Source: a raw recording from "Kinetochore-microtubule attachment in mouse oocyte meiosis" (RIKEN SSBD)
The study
The authors image live mouse oocytes and ask how the stability of kinetochore-microtubule attachments is controlled during meiosis I, examining Aurora B/C kinase, the phosphatase PP2A-B56, BubR1 and Cdk1.

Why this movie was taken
It is one of a set of oocytes expressing mNeonGreen-Nsl1, PP2A-B56ε-mNeonGreen or PP2A-B56ε-mNeonGreen-Nsl1. Nsl1 is a kinetochore protein, so joining B56ε to it was presumably meant to place the phosphatase at kinetochores, with the other fusions for comparison (inferred; the purpose is not recorded). The file name lists the first and third fusions; which one this oocyte had is not recorded. Left panel: fluorescence, green the fusion, magenta H2B-mCherry (chromosomes), a confocal maximum projection of 17 planes 1.5 µm apart, so depth is lost. Right panel: transmitted light, middle plane only. Field 30 µm, 0.068 µm per pixel. 60 frames, about 15.1 min apart, 0 to 891.3 min; events between frames are missed. The stage at the first frame and any drug treatment are not recorded. One frame is missing (black). Whole-field jumps are probably microscope re-centring. Smoothed, gamma 0.8, contrast fixed for this movie alone, bleaching uncorrected: do not compare brightness with other movies.

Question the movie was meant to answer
Where is the green fusion over time, and how do the chromosomes arrange themselves and behave as meiosis proceeds in such an oocyte?

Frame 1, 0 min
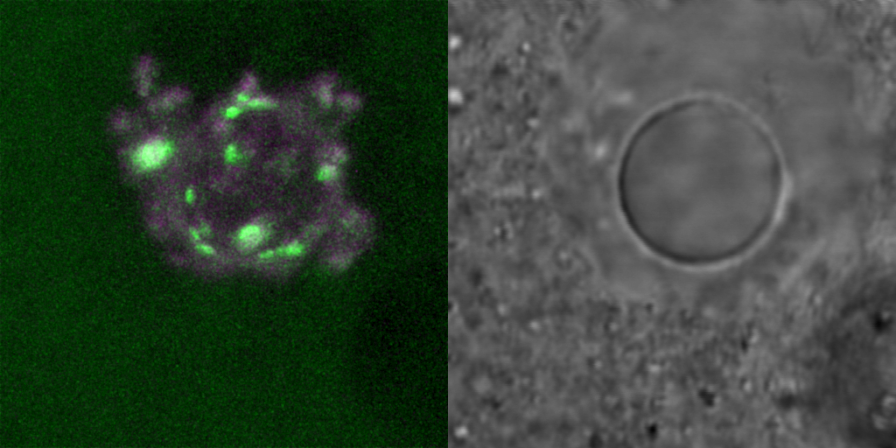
The oocyte is still in prophase I arrest: its nucleus, the germinal vesicle, looks intact. In transmitted light a smooth, granule-free nuclear region surrounds a nucleolus about 11 µm across, and the H2B-labelled chromatin wraps around that nucleolus, with loosely condensed strands extending into the nucleoplasm. This perinucleolar arrangement is typical of fully grown mouse oocytes that are competent to resume meiosis.

The fusion is already concentrated in about ten discrete patches on this chromatin, far fewer than the 40 centromere pairs of 20 bivalents. Mouse centromeres cluster in heterochromatic chromocentres, so the patches are probably grouped centromeres; the two largest coincide with dense H2B. A dimmer pool fills the cytoplasm and seems lower in the nucleoplasm.

Normally, Cdk1 activation breaks down the nuclear envelope, the chromosomes condense, and a spindle assembles without centrosomes. Kinetochores then capture microtubules, and over several hours Aurora B/C destabilises incorrect attachments while PP2A-B56, recruited through BubR1, opposes that phosphorylation. The bivalents align, then homologues separate and a polar body is extruded. If this oocyte carries B56ε-Nsl1, the movie tests whether phosphatase held at kinetochores alters alignment or segregation; if it carries Nsl1 alone, it is the comparison. Centromeric patches alone cannot tell us which.

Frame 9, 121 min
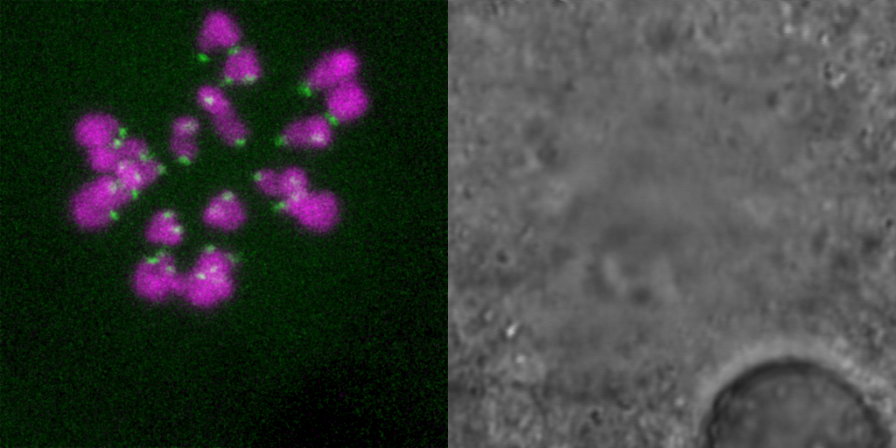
The oocyte has resumed meiosis and is now in prometaphase I. Its nuclear outline and nucleolus were still visible at 30 min and gone by 45 min, so germinal vesicle breakdown fell between them, probably driven by rising Cdk1 activity. The nucleus was already changing at 30 min: the nucleolar edge had roughened and the fusion had flooded the nucleoplasm, which was dimmer than the cytoplasm at 15 min but now brighter than it. Faster import would explain an excess over the cytoplasm; a leaking envelope is also possible, with organelles diluting the cytoplasmic signal. The chromatin then condensed into thick threads and into compact bodies by 60-76 min. Crowded masses separated more slowly into individual bivalents, now spread around a chromosome-poor centre, some still overlapping.

The fusion's large patches broke up into many small paired or single foci on the bivalents, as expected when clustered centromeres separate. Most peripheral bivalents turn these foci inward and their arms outward. In other mouse oocytes, bivalents at this stage spread over a ball of microtubules; here kinetochores are probably drawn toward such a ball while motors push the arms outward, although microtubules are unlabelled. There is no metaphase plate yet, and kinetochore localisation fits either candidate fusion.

The dark round body nearby is not the nucleolus, since both were present at 30 min.

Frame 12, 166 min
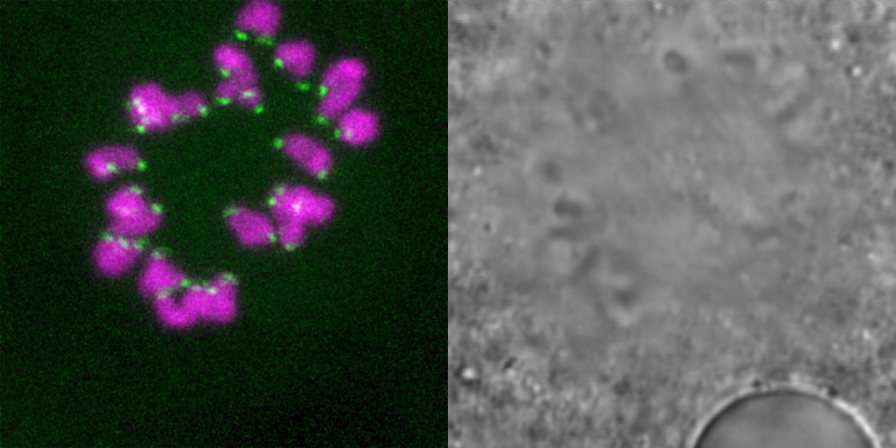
The bivalents have cleared the centre of the group and formed an irregular ring. At 121 and 136 min several still lay inside the group; by 151 min one obvious inner bivalent remained, and now none overlies the central space, about 8-10 µm across. Because the projection collapses depth, that empty centre argues against bivalents covering a whole sphere and favours a belt seen roughly end-on.

This resembles the prometaphase belt described in other mouse oocytes, where chromosomes gather around the middle of the forming spindle before stable biorientation. Here a microtubule mass probably fills the centre, with motors pushing arms outward; the granule-poor cytoplasm there fits but does not prove it.

The fusion remains in discrete kinetochore foci, mostly on the ring's inner side. Some bivalents turn both foci inward, as one U-shaped bivalent showed at 151 min, while others carry them at opposite ends. Orientation is therefore mixed, and there is no clear metaphase plate or homologue separation.

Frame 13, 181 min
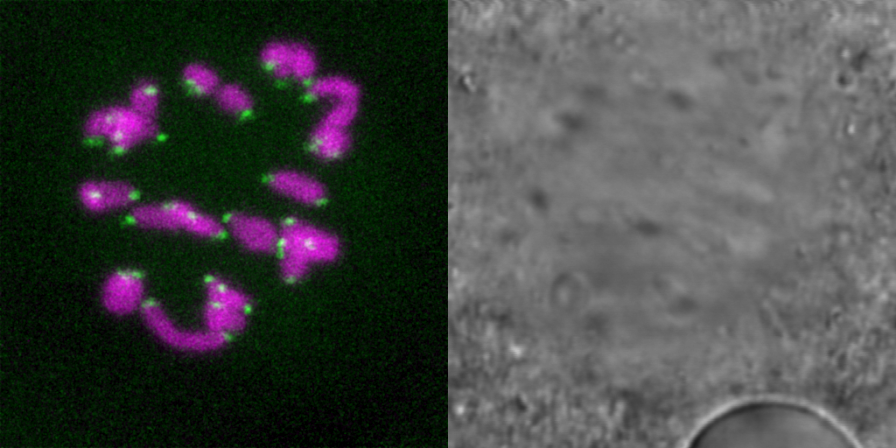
Several bivalents now look pulled from both ends, suggesting that the spindle is gaining a bipolar axis and some kinetochores are coming under opposing forces. Two bivalents, overlapping or end to end, lie across the formerly empty centre with fusion foci at their outer tips. With their neighbours, they make a slanting row whose long axes roughly agree. Faint parallel streaks in transmitted light run in a similar direction, but they coincide with H2B-labelled bivalents and are therefore mostly the chromosomes themselves, not evidence of spindle fibres.

Orientation remains mixed: one rounded bivalent below the row still turns its foci inward, and a long, bowed one beside it appears stretched between its end foci. There is no metaphase plate, and homologues have not clearly separated.

My end-on belt reading now looks doubtful, since this apparent axis lies largely in the image plane, unless the spindle turned. Stretching about 2.5 h after envelope breakdown would fit phosphatase-stabilised attachments, but it does not identify the fusion.

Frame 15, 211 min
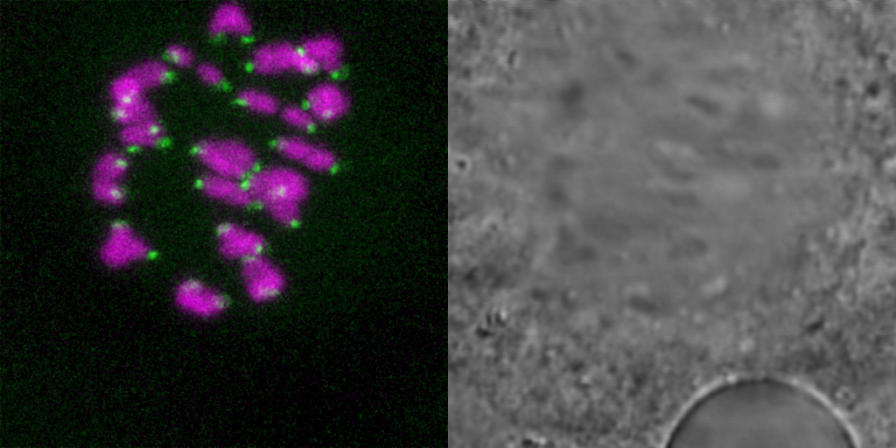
The forming spindle is bringing more bivalents under opposing pulls and gathering them beside one another instead of end to end. The slanting row persisted at 196 min, but by 211 min its middle bivalents had moved away from the left-hand ones and lay stacked with their neighbours. Several now share a similar long axis, with fusion foci at opposite ends, as expected for bioriented homologues still joined by chiasmata. They form a loose column across that axis. The whole group still spans about 16 µm along the axis, so this is an agreement in orientation rather than a metaphase plate.

Attachment is not uniform. Bivalents along the left edge remain outside the column, and some still turn both foci inward. The long, bowed bivalent was still stretched at 196 min; a compact body now lies near its place, suggesting that tension was released, perhaps by detachment, although tilting in depth could also shorten it.

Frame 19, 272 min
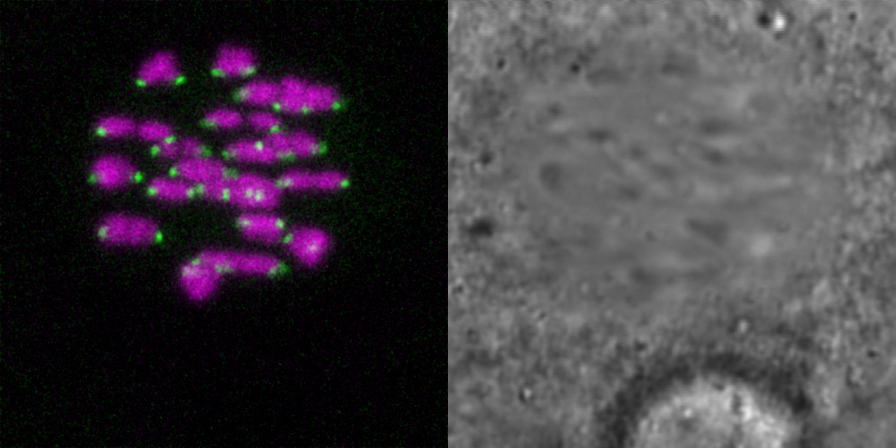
The bivalents have turned onto a common spindle axis faster than they have congressed. At 211 min, their orientation was mixed, especially along the left edge. By 242 min many lay parallel, and now most carry fusion foci at opposite ends along roughly the same axis. Several show two H2B lobes drawn apart, as expected for homologues pulled toward opposite poles while chiasmata still hold them. The two outermost bivalents at the top bend instead: their foci spread to either side and their arms point outward, suggesting biorientation at the spindle surface.

There is still no metaphase plate: the bivalents span about 17 µm along the axis, and some apparently bioriented ones sit well to the left of the main group. About 4 h after envelope breakdown, stable attachments probably formed before forces could centre every bivalent. Tethered phosphatase could favour this, but ordinary prometaphase could produce it too. Homologues have not clearly separated; overlap in the projection makes some pairings uncertain.

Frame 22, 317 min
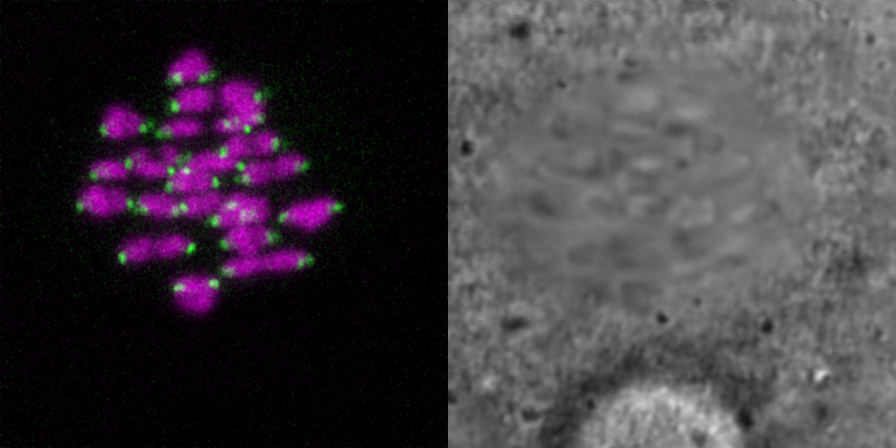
The spindle is bringing more bivalents under opposing pulls, but still not gathering them into a plate. One rounded bivalent on the lower right, whose foci were not clearly at opposite ends at 272 min, carried them on opposite sides by 287 min and is now stretched between them. The isolated lower-left bivalent also lengthened, from about 3.8 to 4.7 µm between foci, and shifted inward. Its two H2B lobes are again joined, so this is tension across chiasmata, not separation.

Yet the group still spans about 17-18 µm along the axis, and a bioriented bivalent remains at its left edge. Bivalents at the top and bottom keep both foci inward and arms outward, probably riding the spindle surface.

Nearly 5 h after envelope breakdown, biorientation without centring suggests that stable attachment is not what is lacking; centring forces may be unbalanced. Kinetochore-tethered B56 remains one possible cause, but the fusion's identity is still unknown.

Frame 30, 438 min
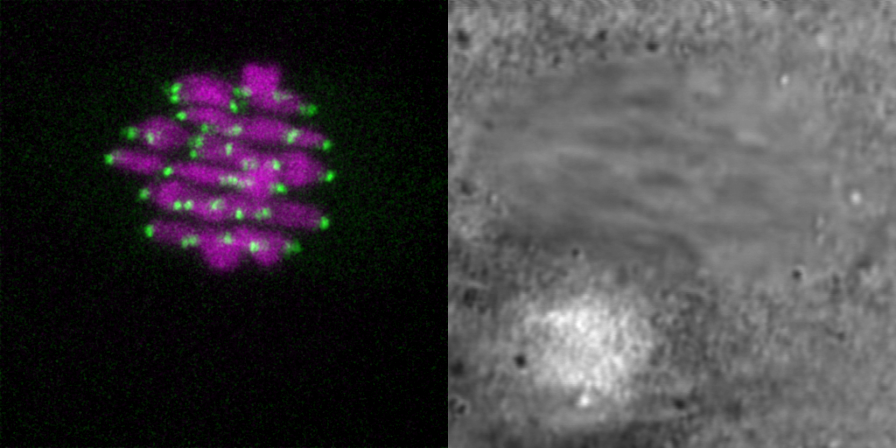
The spindle is narrowing and lengthening, and the bivalents are packing together with it. The granule-poor zone has changed from a broad oval to an elongated barrel, about 25 by 14 µm, reaching several µm beyond the chromosomes at both ends. Across the axis, the bivalent group narrowed gradually from about 18 to 14 µm as the isolated bottom bivalent was drawn against its neighbours. Along the axis it shortened less, from about 17 to 15 µm, mostly before 380 min and little since. Its axis also swung one way and back, so the spindle probably rotated as a unit.

Congression has therefore slowed. Most bivalents are stretched between foci at opposite ends, yet they lie two or more per row rather than sharing one plane. Arms still point outward at the top and bottom.

Almost 7 h after envelope breakdown, bipolar spindle shaping has outrun chromosome alignment, whereas in other mouse oocytes spindle elongation is followed by a plate at the equator [PMC12457643]. Premature, phosphatase-stabilised attachment could do this, but the fusion remains unidentified. Chiasmata still hold homologues together, with no anaphase.

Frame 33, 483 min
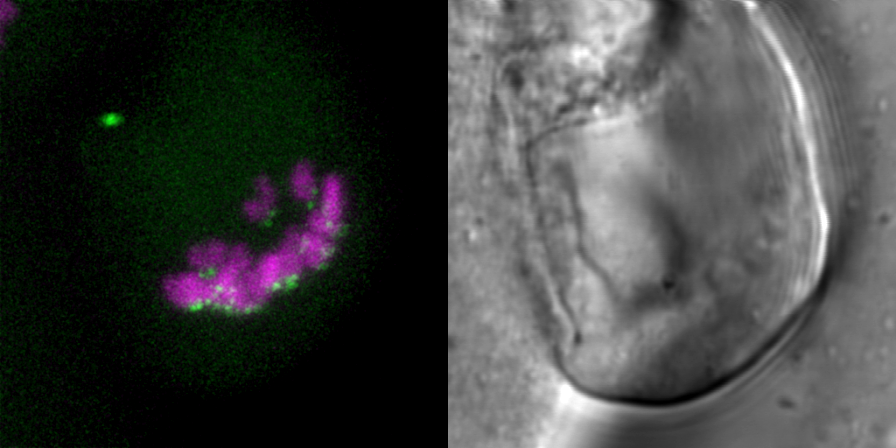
The oocyte has gone through anaphase I and is extruding its first polar body, all within 30 min. At 453 min the bivalents were still stretched but spread along the axis, with no tight plate. Now one chromosome set forms an arc inside a rounded lobe bounded by the cell surface; a fragment of H2B about 24 µm away is probably the other set, mostly outside the field. Most fusion foci lead toward the outer cortex while arms trail, as expected for homologues pulled poleward after separase cleaves arm cohesin.

Anaphase onset without a visible plate suggests the checkpoint was satisfied by attachment, not alignment. Two chromosome bodies trail the arc, foci facing poleward; they may be laggards, or the rim of a cup flattened by projection. Accurate segregation cannot be judged.

A bright fusion spot without H2B lies roughly midway between the sets, near a dark cleft in the cytoplasmic signal. It may mark the midbody, or be an aggregate.

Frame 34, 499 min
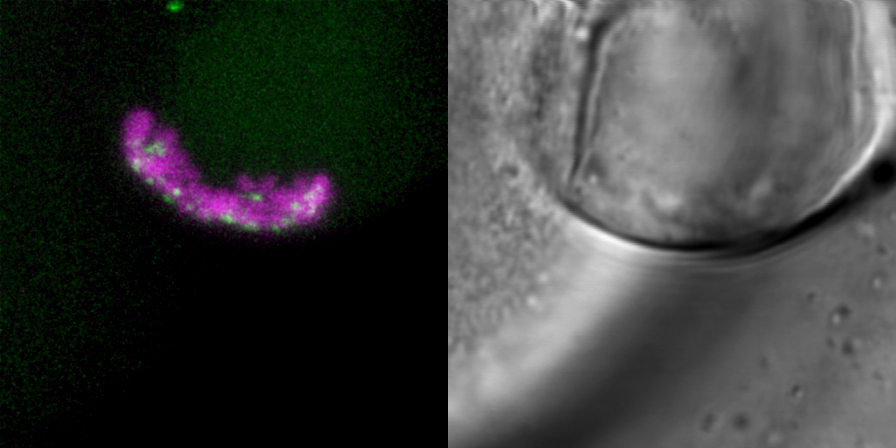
The oocyte is completing anaphase I: the visible homologue set has moved into the end of the lobe and compacted against its cortex. Its outer edge was about 6 µm from the cell boundary at 483 min and now nearly touches it, allowing for the single transmitted-light plane. The arc is still about 14 µm wide but thinner, and its chromosomes merge into one band. Kinetochore foci still mostly lead on the cortical side, so poleward pulling probably continued as the spindle elongated.

The two trailing bodies are no longer separate. Small H2B lobes with a focus remain on the arc's inner face, so any laggards seem to have rejoined this set, although a turning cup could look similar.

A sharp membrane boundary now flanks the smooth lobe, which is probably the first polar body. The fusion spot lies near that boundary, about 13 µm from the chromosomes as before; this favours a midbody but does not prove it. The other set is out of view, so equal segregation cannot be judged.

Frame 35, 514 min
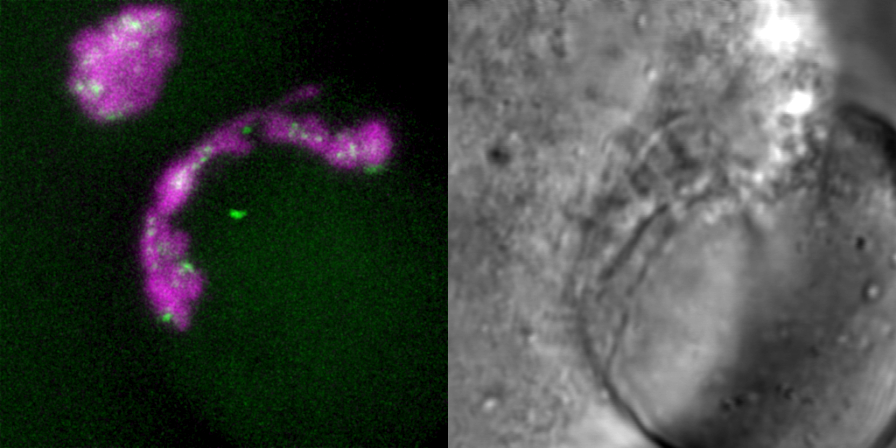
The oocyte is in late anaphase or telophase I, and its two homologue sets, now both in view, have taken very different shapes. One is a compact, still-condensed mass about 7 µm across in the granular cytoplasm. The other, probably the set followed earlier, is drawn out along the edge of the smooth lobe, an arc now about 18 µm from tip to tip. It thins near its middle, and a faint H2B strand, probably a chromosome arm, projects from it. The compact mass therefore probably stays in the oocyte, while the arc belongs to the polar body.

The sets look closer than at 483 min, and the arc now bulges toward its partner. The polar body or the whole oocyte has probably rolled, tilting the division axis into depth; true recoiling of the sets is possible but less likely.

The H2B-free fusion spot is now about 5 µm from the arc, on the side away from the other set, so my midbody reading is weaker; an aggregate fits equally well. Equal segregation remains unproven.

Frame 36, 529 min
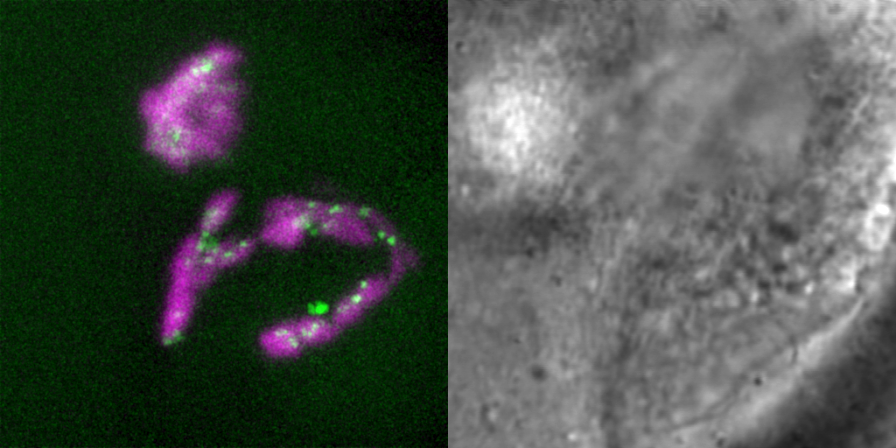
The oocyte has finished separating homologues but is keeping both sets condensed, and the broader set is losing its single-band shape. The arc has become an open loop about 17 µm across, with a forked piece on one side almost detached and only thin H2B bridges joining its thicker segments. Several fusion foci gather at the fork with arms radiating outward, so these kinetochores may be drawn to a common microtubule focus. Elsewhere the foci line the segments. As the spindle reorganises after anaphase, poleward pulling probably weakens and lets the set disperse, though a tilted cup or ring could also project as a loop.

The compact set now has a dim middle and a brighter curved edge, as a ring or plate turning in depth might.

The smooth lobe's sharp boundary is no longer visible between the sets, which remain about 12 µm apart. The polar body may have retracted or rolled out of the single transmitted-light plane, so my assignment of the arc to it is now uncertain. The H2B-free spot, now beside the loop, looks more like an aggregate.

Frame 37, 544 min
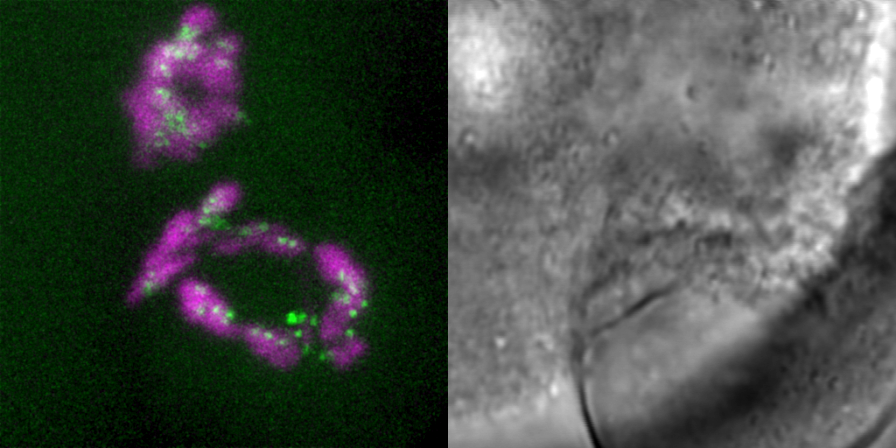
Both separated chromosome sets are still condensed, and each now surrounds a clear centre. The compact set has opened from the plate-like mass with a dim middle into a rosette about 8 by 11 µm across, with individual chromosomes bulging from its rim. The broader set has closed its open side into a thin, segmented ring about 16 µm long, although the forked chromosomes still project from it. Microtubules probably fill each centre, either remnants of the anaphase spindle or new arrays. Mouse oocytes normally enter meiosis II without decondensing, so this could be early reorganisation toward it; tilting in depth may also have exposed rings that already existed.

The fusion remains in small foci, some paired, along both sets, so kinetochores keep it after anaphase.

A sharp membrane fold again borders a smooth lobe, making full retraction of the polar body less likely than rotation out of focus. The broader ring overlaps that border in projection, so which cell holds it is unresolved.

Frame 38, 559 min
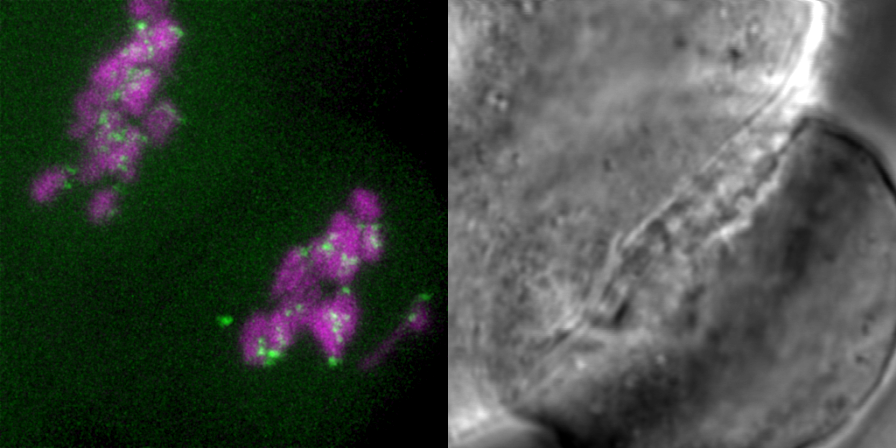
The oocyte has completed, or nearly completed, the partition of its homologues: one chromosome set lies in the granular oocyte and the other just inside a large polar body. A continuous double-edged seam, about 28 µm long, now separates the two, although a narrow bridge out of focus cannot be excluded. This settles the broader set's compartment in favour of the polar body, assuming the sets kept their identities as the cell rolled.

Both sets now form elongated bands roughly parallel to the seam, with centres about 18 µm apart. The rings at 544 min were therefore probably disc- or ring-like sets tilted in depth, more than new reorganisation. Yet some spreading seems real: two chromosomes lie off the end of the oocyte's band, as poleward forces probably relax.

In the polar body, one thin chromosome lies apart on the side away from the oocyte, about 12 µm from the seam. It runs parallel to the seam with its fusion focus at one end, so it is not oriented as if its kinetochore were still being pulled straight away from the oocyte; it may be detached or held by stray microtubules. The H2B-free spot has shifted out beside the seam, so midbody and aggregate both remain possible.

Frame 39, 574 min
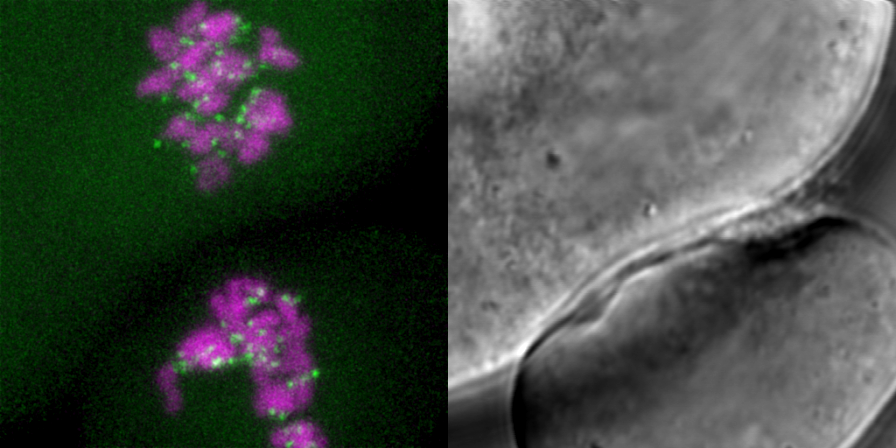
The oocyte and its polar body are now separated along nearly the whole visible contact. A cleft low in cytoplasmic fusion signal runs between them through the projection, and each cell has its own rounded edge in transmitted light. This makes the cytoplasmic bridge left open at 559 min less likely, though a thin one outside the imaged depth is possible.

The oocyte's chromosomes have probably begun to loosen from their anaphase grouping. The 16 µm band is now a broad cluster about 11 by 13 µm, with individual condensed chromosomes resolved. In its lower part many fusion foci face the inner gaps and arms point outward, as if kinetochores were drawn to new microtubules for meiosis II. Cell rolling may also have turned a disc face-on.

The polar body's set is an uneven arch with at least one thin chromosome at its side, so it remains condensed but disordered. The H2B-free spot is no longer identifiable near the seam, leaving its nature unresolved.

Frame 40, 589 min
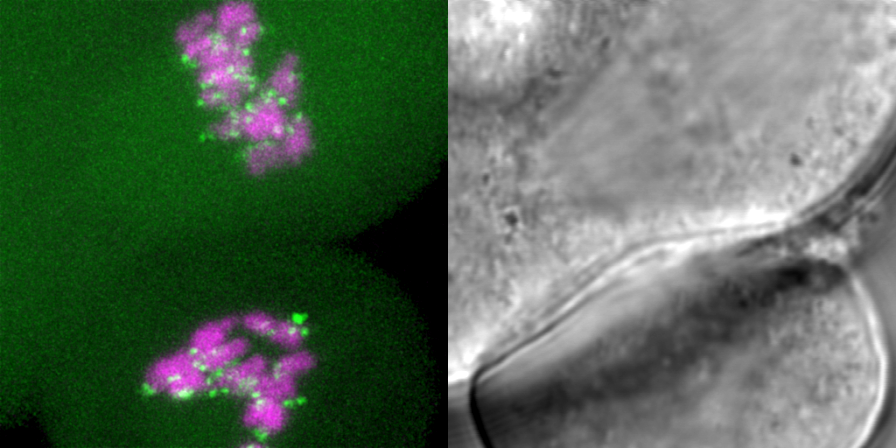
The oocyte's chromosomes are probably starting to organise on a meiosis II spindle. In 15 min the broad cluster has narrowed into a slanting column at least 12 µm long and about 6 µm across, with fusion foci along both flanks, as expected if sister kinetochores begin to face opposite poles. Faint streaks in the granule-poor cytoplasm run roughly across that column and could mark the spindle's direction, but microtubules are unlabelled. A disc rolling edge-on would also look narrower, and foci remain inside the column, so I would not call this a metaphase II plate yet.

The polar body's chromosomes have spread from an uneven arch into an open group, many with foci at their outer ends. They stay condensed, with no sign of nuclear re-formation. An unusually bright fusion spot at one chromosome tip may be clustered kinetochores or the earlier H2B-free spot.

The seam persists, but the cleft in cytoplasmic signal is less distinct, probably because the rounded cells now overlap in projection; a thin bridge remains possible.

